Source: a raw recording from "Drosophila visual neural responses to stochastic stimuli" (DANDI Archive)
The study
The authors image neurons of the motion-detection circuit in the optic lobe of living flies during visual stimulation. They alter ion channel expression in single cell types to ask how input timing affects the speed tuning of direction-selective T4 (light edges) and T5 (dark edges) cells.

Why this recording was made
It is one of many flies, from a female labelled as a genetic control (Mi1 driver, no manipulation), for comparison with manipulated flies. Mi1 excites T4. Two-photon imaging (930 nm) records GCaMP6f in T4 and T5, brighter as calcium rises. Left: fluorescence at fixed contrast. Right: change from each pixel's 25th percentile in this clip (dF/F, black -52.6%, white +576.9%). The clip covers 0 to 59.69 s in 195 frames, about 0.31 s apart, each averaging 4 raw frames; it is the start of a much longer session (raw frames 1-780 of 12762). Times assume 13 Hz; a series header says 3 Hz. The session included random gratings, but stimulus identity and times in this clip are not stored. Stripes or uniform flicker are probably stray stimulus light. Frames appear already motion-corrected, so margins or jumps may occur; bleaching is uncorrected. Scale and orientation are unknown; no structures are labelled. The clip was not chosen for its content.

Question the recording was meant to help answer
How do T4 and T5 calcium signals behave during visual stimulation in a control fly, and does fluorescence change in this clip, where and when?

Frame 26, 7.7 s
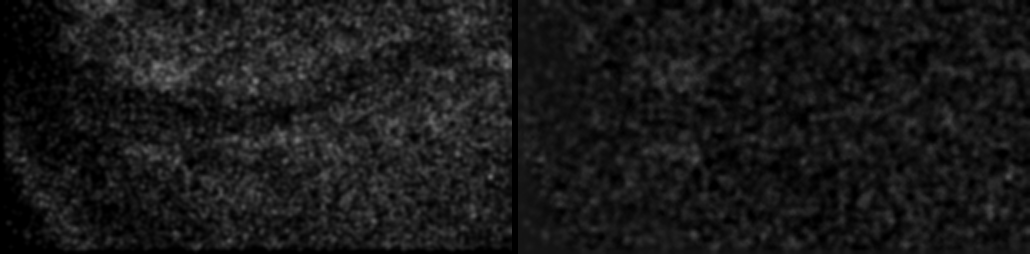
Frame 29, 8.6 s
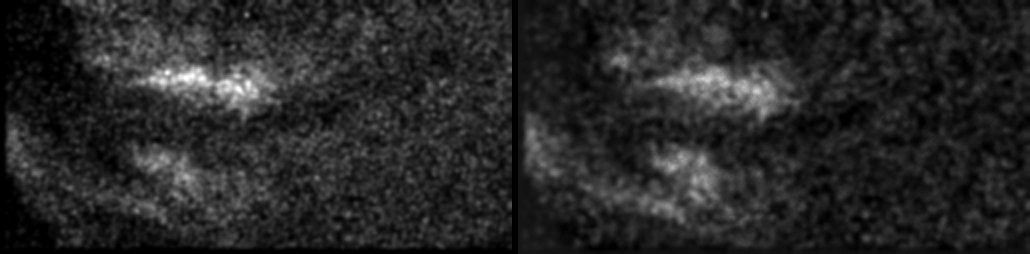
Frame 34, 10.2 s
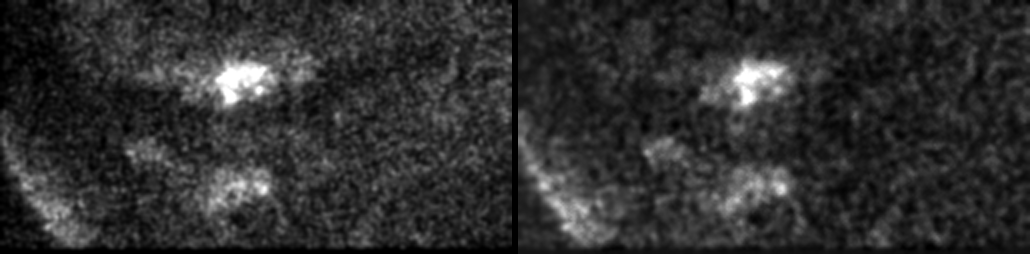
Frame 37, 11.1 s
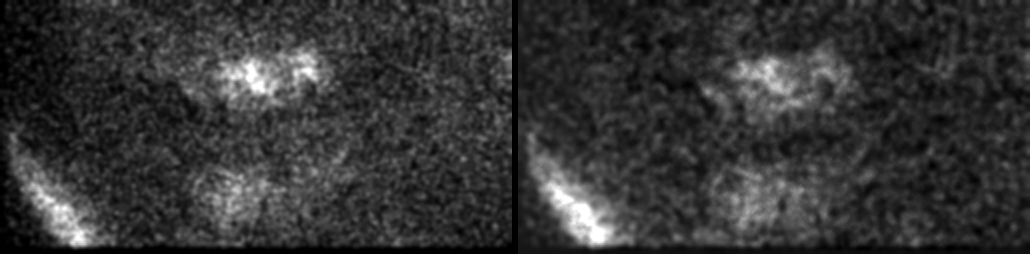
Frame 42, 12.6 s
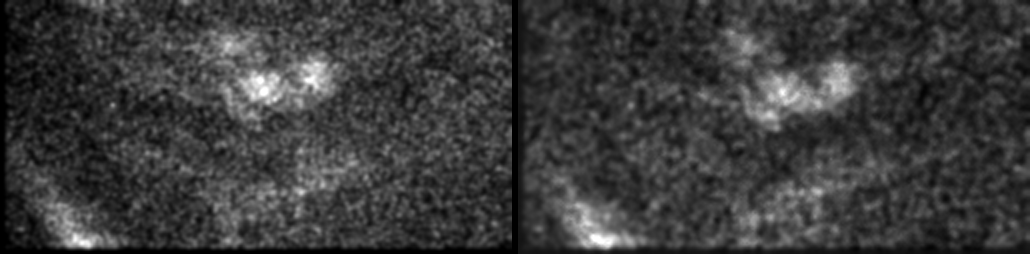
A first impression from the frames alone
Activity may repeat fully every two light cycles (about 49 s), with alternate cycles differing. Seen: bouts 1 and 5 (8.6 and 57.8 s) look more like each other than like bout 3. At 32.9 s the second sheet's cleft margin is strongly active, but it is dim at 8.3-8.6 and 57.8 s. The scattered far-half spots at 1.5 s resemble those at 51.1 s, about two light periods later, whereas at the intermediate phase (25.5-27.1 s) quite different mid-field patches are active. The cleft-margin burst at 14-15 s has no counterpart near 39 s, and the far-end activity at 41.8-44.3 s has none near 17-20 s. Inference: two alternating stimulus versions (for example direction or grating pattern) share one luminance cycle, so the 24.6 s repeat in the notes may be only half the true period. Chance similarity is possible with so few cycles, and the brief far-half response at 53.5 s has no clear match near 4.3 s.

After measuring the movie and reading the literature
Alternate light cycles match opposite-direction edge sweeps
Successive light cycles evoke different activity in this fly, and in three of five other flies activity clearly runs across the image one way in the first cycle and the opposite way in the second, as if edges had swept the screen in opposite directions; a full repeat every two cycles is not shown and looks unlikely.

What cannot be tested comes first. There is no stimulus log, the source Methods could not be opened, and the frames after 59.7 s are unavailable. No repeat period can be established here, and motion direction is inferred.

T4 and T5 cells report moving light and dark edges, and their axons sort by preferred direction into lobula plate layers. The first reader saw alternate light cycles look different, and cycles 1 and 2 do differ. In the main fly the mid cleft margin reaches 7.5 noise units in cycle 2 but 2.8 and 1.2 at matching times in cycles 1 and 3; the far-margin burst at 14-15 s (21.3) has no partner near 39 s (0.3), and the far-end activity at 42-45 s (24.5) little at 17-20 s (3.0).

Sibling flies suggest why. In 3 of 5 other movies the waves at light-on and light-off run left to right in the image in cycle 1 and right to left in cycle 2; a fourth shows this for light-on only and the fifth cannot be tested. The active band also lies nearer the dark cleft row in cycle 2 in two movies, less securely in a third. I infer one light and one dark edge moving the same way per cycle, then the reverse. The main fly itself is less orderly: two of its four sweeps have a stable order, one has no stable sign, and no consistent depth shift was found.

The 49 s repeat is poorly supported. In the main fly cycle 3 starts slightly more like cycle 1 (0.87 versus 0.80), but among five others one agrees, one disagrees and three are undecided. In other3 and other6, pixels active early in cycle 3 were quiet in both earlier cycles, which suggests a third stimulus; these are single events, and a common order across flies is assumed. The resemblance of 1.5 s to 51.1 s is no better than to 14.8 s.

Could processing make this? Averaging four raw frames blurs 0.3 s, too little to reverse waves lasting seconds; taking column maxima does not impose an order; reversal survives removal of shifted frames. The excerpt, with under three cycles, does limit the period claim, and mirroring makes left and right image terms only.

The nearest paper opened, PMC13211874, begins T4/T5 sessions with light and dark edges in four directions, predicting about 98 s or a shuffled order. The biology is known. The reader was right that the 24.6 s light cycle hides different stimuli, and probably wrong about two versions.

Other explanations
1. Strict two-version alternation, 49 s: for, main 0.87 vs 0.80 and other6 0.33 vs 0.08. Against: other5 -0.23 vs 0.15, and pixels active in cycle 3 were quiet at the same phase of both earlier cycles in other3 (-0.1, 2.4, 6.7) and other6 (0.9, -0.3, 4.5); other2 weaker (5.1, 2.4, 8.4); no such contrast in main, other4 or other5. Assumes flies saw the same order. 0.08.
2. Four directions (about 98 s) or shuffled order: for, published practice, the third pattern above, and cycle 3 lacking or weakening cycle 2's early patch in other2 (7.2 to 2.2), other3 (18.9 to 0.1), other4 (34.5 to 13.1), other6 (4.7 to -0.3). Against: cycle 3 truncated, single events. 0.8.
3. Same stimulus each cycle with variable responses: opposed by wave reversal in 3 of 5 movies; may explain the small c1-c3 advantage. 0.06.
4. Motion, bleaching or display artefact: opposed by local patches, background subtraction, and reversal surviving removal of shifted frames. 0.03.
Separate point: the 1.5 s spots may be a start-of-session transient, about 0.7.

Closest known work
Nearest: PMC13211874 (opened, passages): T4/T5 recordings 'always started by showing ON and OFF edges moving into four directions' for ROI selection; other laboratory, 20 deg/s. Nothing biological is left as new; only the probable order in these clips.
PMC8769539 (opened, passages): ROIs from ON and OFF edges in four directions, retinotopic T4/T5, layers A and B of opposite horizontal preference; averaged tuning, not raw waves.
PMC5047565 (opened, passages): cardinal motion activates specific lobula plate sublayers; gratings, GCaMP5.
PMC10522332 (opened, passages): similar rig (930 nm, 6-13 Hz), T4/T5 ROIs by light versus dark edge response; sequence not given in passages read.
PMC5582866 (not opened, abstract only): T4 ON, T5 OFF, four cardinal subtypes.

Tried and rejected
Whole-clip lag correlations: dominated by sustained structure in other5 and other6. Time-reversed map matching: mixed (light-on reversed vs same: main 0.49 vs 0.42, other2 0.31 vs 0.19, other3 0.19 vs 0.17, other4 0.42 vs 0.28, other5 0.36 vs 0.40, other6 0.08 vs 0.08; light-off mixed too, and other6 against, -0.02 vs 0.32), so not used as evidence. Stray-light ramp shape as a direction cue: too noisy. My earlier statement that the clip ends before any diagnostic wave was too broad: the right-to-left sweep is visible within cycle 2's first 3 s in several flies, so cycle 3 was tested against it; only the return of cycle 1's later burst is outside the clip. My earlier statement that the layer shift was one fly was widened after measurement, with the limits given.

